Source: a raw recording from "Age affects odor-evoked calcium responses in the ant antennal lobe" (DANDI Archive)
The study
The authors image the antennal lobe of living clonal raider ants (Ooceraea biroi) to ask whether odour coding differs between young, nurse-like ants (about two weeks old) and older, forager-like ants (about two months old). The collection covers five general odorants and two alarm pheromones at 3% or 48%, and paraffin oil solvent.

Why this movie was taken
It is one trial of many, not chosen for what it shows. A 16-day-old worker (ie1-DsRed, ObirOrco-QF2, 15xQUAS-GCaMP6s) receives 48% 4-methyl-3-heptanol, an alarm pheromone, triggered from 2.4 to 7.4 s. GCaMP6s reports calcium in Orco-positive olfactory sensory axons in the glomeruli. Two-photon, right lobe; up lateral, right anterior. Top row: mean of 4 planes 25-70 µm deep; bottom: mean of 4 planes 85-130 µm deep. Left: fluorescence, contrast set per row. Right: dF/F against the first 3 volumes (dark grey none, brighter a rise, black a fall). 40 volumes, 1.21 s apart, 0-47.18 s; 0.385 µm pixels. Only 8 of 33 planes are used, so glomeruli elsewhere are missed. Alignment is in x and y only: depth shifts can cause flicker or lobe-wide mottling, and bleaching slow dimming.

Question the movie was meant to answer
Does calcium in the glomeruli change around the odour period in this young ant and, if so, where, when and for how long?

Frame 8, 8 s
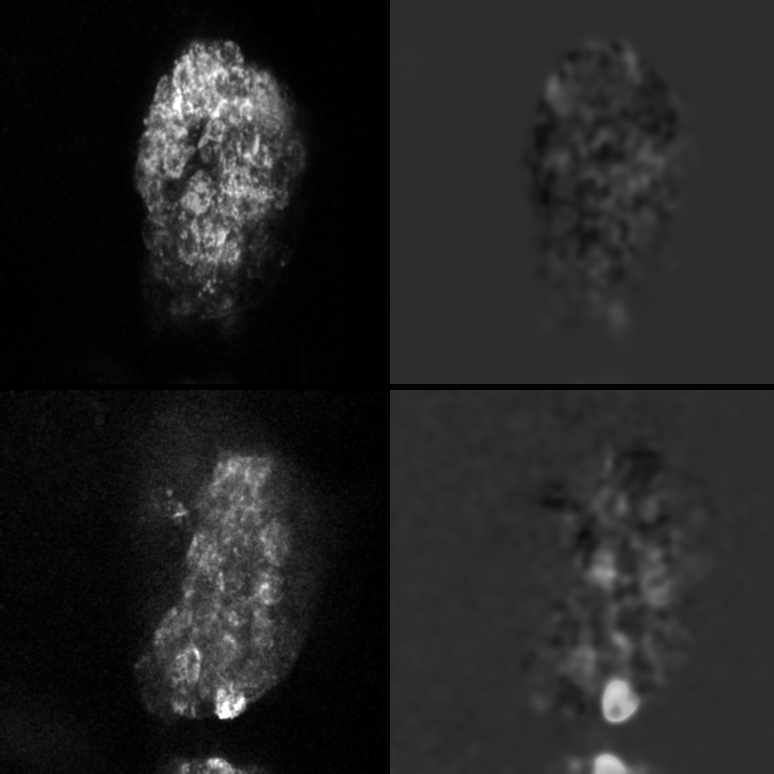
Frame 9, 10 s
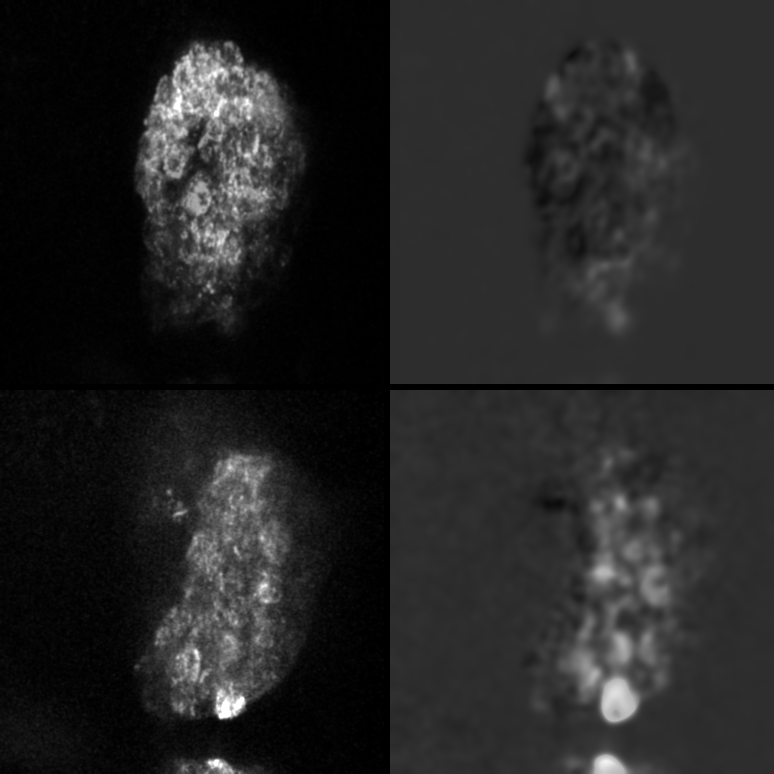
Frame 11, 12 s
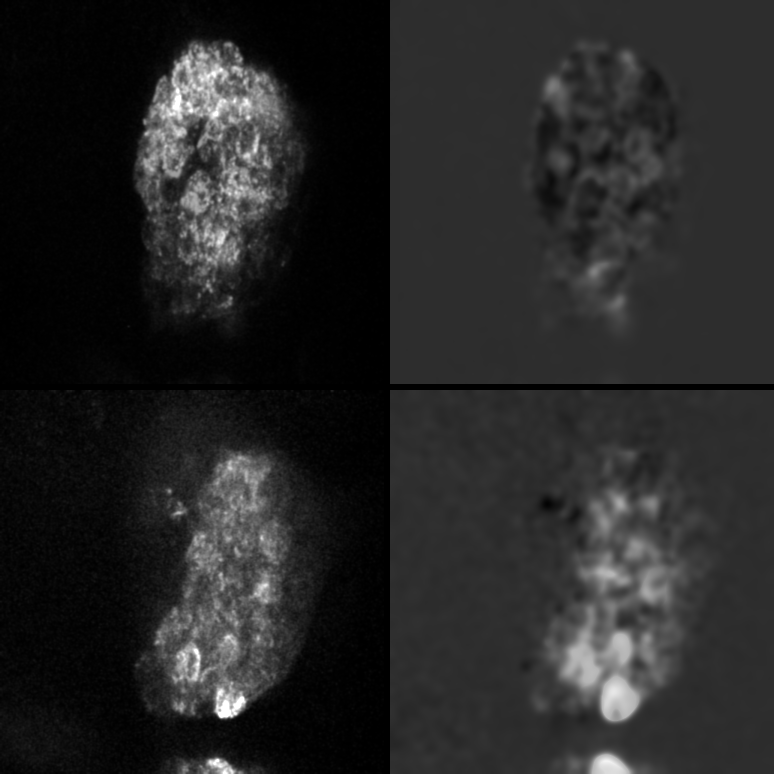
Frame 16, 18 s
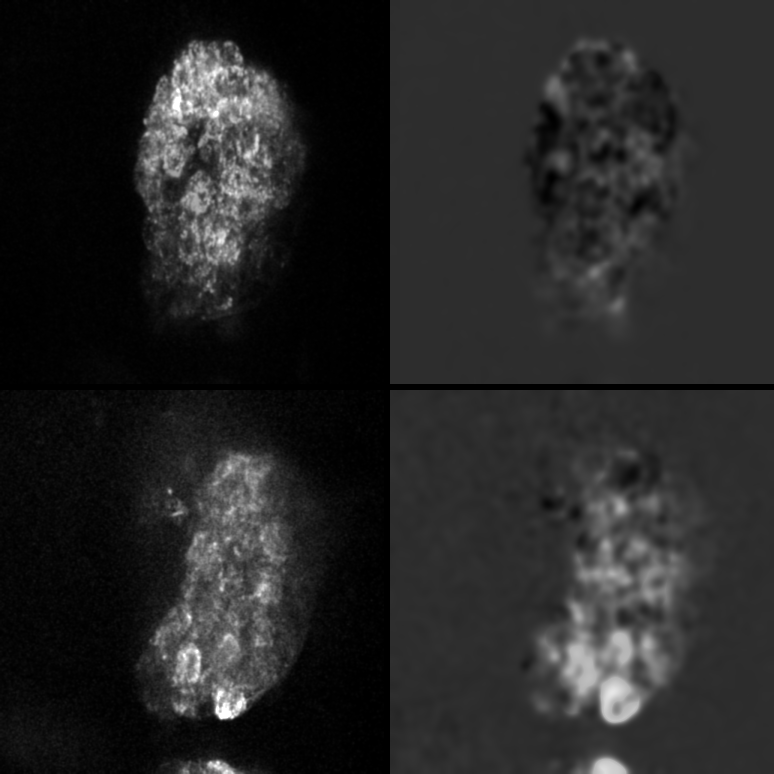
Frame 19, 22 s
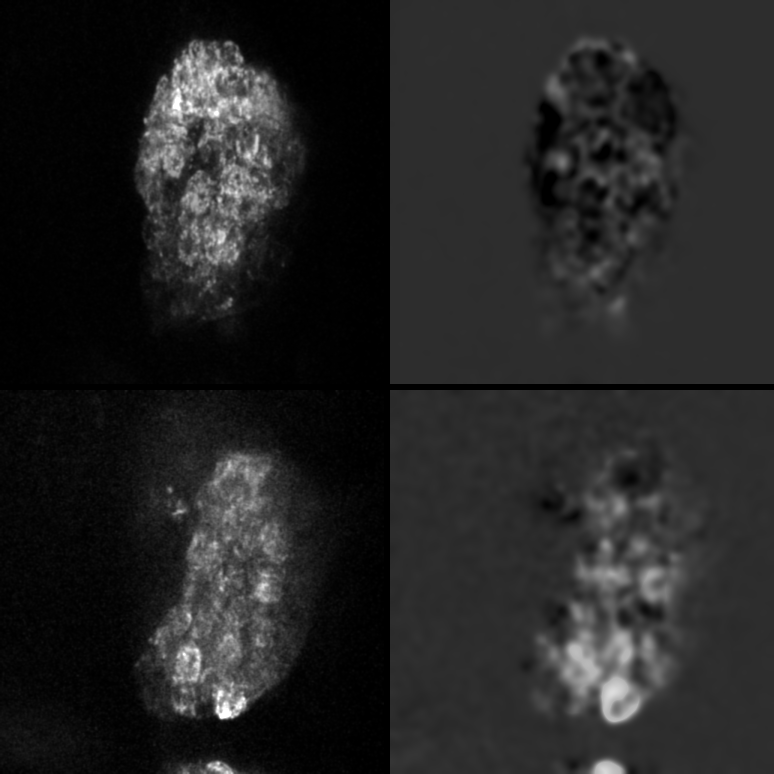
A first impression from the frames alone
A broad, weaker second stage of sensory input grows after the odour trigger has ended. The frames show two stages. The medial-edge glomerulus fills by 7-8 s. Patches across most of the deep slab then rise at 8-12 s, hold to about 22 s and fade. The trigger ended at 7.4 s, so the broad part rises and peaks after it, and slow GCaMP6s decay cannot make a signal keep rising. Inferences: less sensitive receptors join as odour builds up or lingers at the antenna, slowly adapting lateral inhibition onto the axon terminals is released, or a central state signal such as arousal raises terminal calcium across the lobe. The last would be the most novel, because it would make the broad part a reaction to alarm and not a direct odour map. The notes say another trial of the same odour in this ant lacked it, which fits a state-dependent cause but also variable delivery or focal depth.

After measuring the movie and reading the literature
Alarm scent broadly activated smell centre, inconsistently
In one of two trials of a strong alarm scent in the same young ant, much of the deep part of the smell centre lit up weakly about two seconds after its main responding spot; the cause was not tested, and a larger or lingering dose of scent is a likelier guess than a brain-wide alarm state.

The late broad rise is clear in 1 of 5 trials of this odour, weak in another, absent in two and unreadable in one. In this ant it is 1 of 2. The tests that would settle its cause could not be run: solvent trials, an odour trace at the antenna, the third repeat, depth alignment, behaviour and drug block.

What is seen: the medial-edge glomerulus half-rises at 7.1 s and the rest of the deep slab at 9.3 s, reaching about +30% by 12 s, holding to about 18 s and half gone by 26-27 s. A central and an anterior patch join early, so the stages grade into each other. Latency does not grow steadily with distance from the bright glomerulus, so scatter is unlikely to explain most of it. The brain does drift in depth, and drift explains 30% of the spatial pattern, but removing it leaves a mean +34%. The drift proxy briefly reverses during the rise, so a small motion contribution remains. Four-plane averaging may exaggerate the area but not create a two-second lag within one slab.

What is untested is why. The first reader placed the rise after the odour. The 2.4-7.4 s bar marks the trigger; Methods describe delayed diversion through vials, and even hexanone in this ant shows nothing before 4.8 s. Odour may last until 9-10 s (inference), although the estimated broad drive may outlast that. The medial glomerulus is equally sustained, which fits one lingering input felt by a sensitive channel and then by others. Hexanone drives the same lobe broadly in one stage, so breadth does not require alarm. In the repeat without the broad stage the medial glomerulus was later and about 30% weaker, as a smaller dose would give. Against this, total loss of the broad part for so small a difference demands a steep threshold, latency hardly tracks amplitude, the repeat decayed no faster, and focus differed. Carry-over of another odour is not excluded: the map resembles hexanone's slightly above chance. I give varying dose and recruitment about 50%, and central alarm 6-8%.

The nearest paper I opened is the source. It calls this pheromone sparse but reports very broad activation of young lobes by hexanone and isopropanol, and its frame 9-14 window would include this signal. Recruitment with concentration in bees and responses outlasting odour in flies are known. What is left is a weak, inconsistent late stage to this odour, a new case of a known kind. It would take the third repeat and a solvent trial to make it more.

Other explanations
1. Carry-over or contamination from a broad activator (3-hexanone, isopropanol) in shared lines, about 12%. For: seven odours in randomised order through one olfactometer. Ambiguous: map similarity to hexanone r 0.20 (null 95th percentile 0.16), 0.40 after drift subtraction (0.32): slightly above chance, so this is not excluded. Against: a contaminant need not lag the medial glomerulus by 2 s, and hexanone alone rises early.
2. Circuit effect on axon terminals (release of inhibition or lateral excitation), about 10%. For: the delay. Against: honeybee GABA-B inhibition peaks 1.0-2.3 s after odour onset, in projection neurons; hexanone drives the lobe without a second stage; absent in the repeat although the medial glomerulus fired. Untested pharmacologically.
3. Central alarm or arousal state, about 8%. For: delay, breadth, absent in one repeat. Against: upper slab flat except at its medial edge, time course shared with the medial glomerulus, absent in a repeat that drove that glomerulus. No behavioural readout, so untested.
4. Depth motion as main cause, about 5%; as a contributor to the mottling, shown. For: r 0.58 with the late drift map, brief proxy reversal at 9.7-10.9 s. Against: checks and a same-ant repeat that drifts with no rise.
5. Scatter or out-of-focus light, about 5%. For: brightness outside the lobe rose from 50.5 to 53.8 raw units. Against: lobe rose from 323 to 428, and the rise is patchy at glomerular size.
About 10% is left for causes not considered.

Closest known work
NEAREST OPENED: PMC11265976 (source, opened in part). Same: young ants, same indicator, very broad activation by 48% 3-hexanone and isopropanol. Different: this pheromone is called sparse and no second stage is described in the text read. What is left as new: a weak, late, broad stage to this pheromone, clear in 1 of 5 trials and of unknown cause.
PMC3474990 (passages opened): honeybee glomeruli are recruited by rising concentration, with slower decay at high concentration; separate concentrations, not two stages inside one trial, and not ant sensory axons.
PMC5960692 (passages opened): Drosophila sensory axons show on, off and prolonged calcium responses that outlast the odour, with reproducible post-odour maps unlike the odour maps; no late broad recruitment shown in the passages read.
PMC10317235 (passages opened): GABA limits concentration-dependent recruitment in honeybee projection neurons, on a faster time scale.
PMC13733831 (abstract only): synchronous spontaneous sensory activity in ant pupae near eclosion; developmental, not odour-linked.
PMC10334690 (Hart 2023, not in the open collection; title only): sparse and stereotyped encoding.

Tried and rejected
Depth drift as main cause: unlikely, though it shapes the map and was tested only indirectly, by two-dimensional pattern; the proxy did detect the gross motion of the old ant. Spread from the medial glomerulus: unlikely for most of the area. Same map as hexanone: marginal, undecided. Failed scripts: a check (library argument, rerun) and a check (stopped after seven regions). No paper found on delivery dynamics of this odour, so the delivery reading is inference. Corrections to my first draft: a figure of 79% there belonged to another movie (in this movie 96% of responding bins half-rose after 7.4 s); the repeat's medial response is weaker, not comparable; the inverted drive starts nearer 7.5 than 8.5 s.
PROCESSING: each slab averages 4 planes 15 um apart. This can overlay small glomeruli and overstate the area that responds, and can dilute amplitudes. dF/F with a three-volume baseline adds mottling, but I worked from the fluorescence panels. At about 27.5 planes/s the four deep planes span roughly 0.3-0.4 s, too little for a 2.1 s lag inside one slab. Averaging could not make a rise and fall absent from the planes, but a depth excursion in the averaged planes cannot be fully excluded without the 33-plane stack. This trial was not chosen for what it shows, but the finding was.

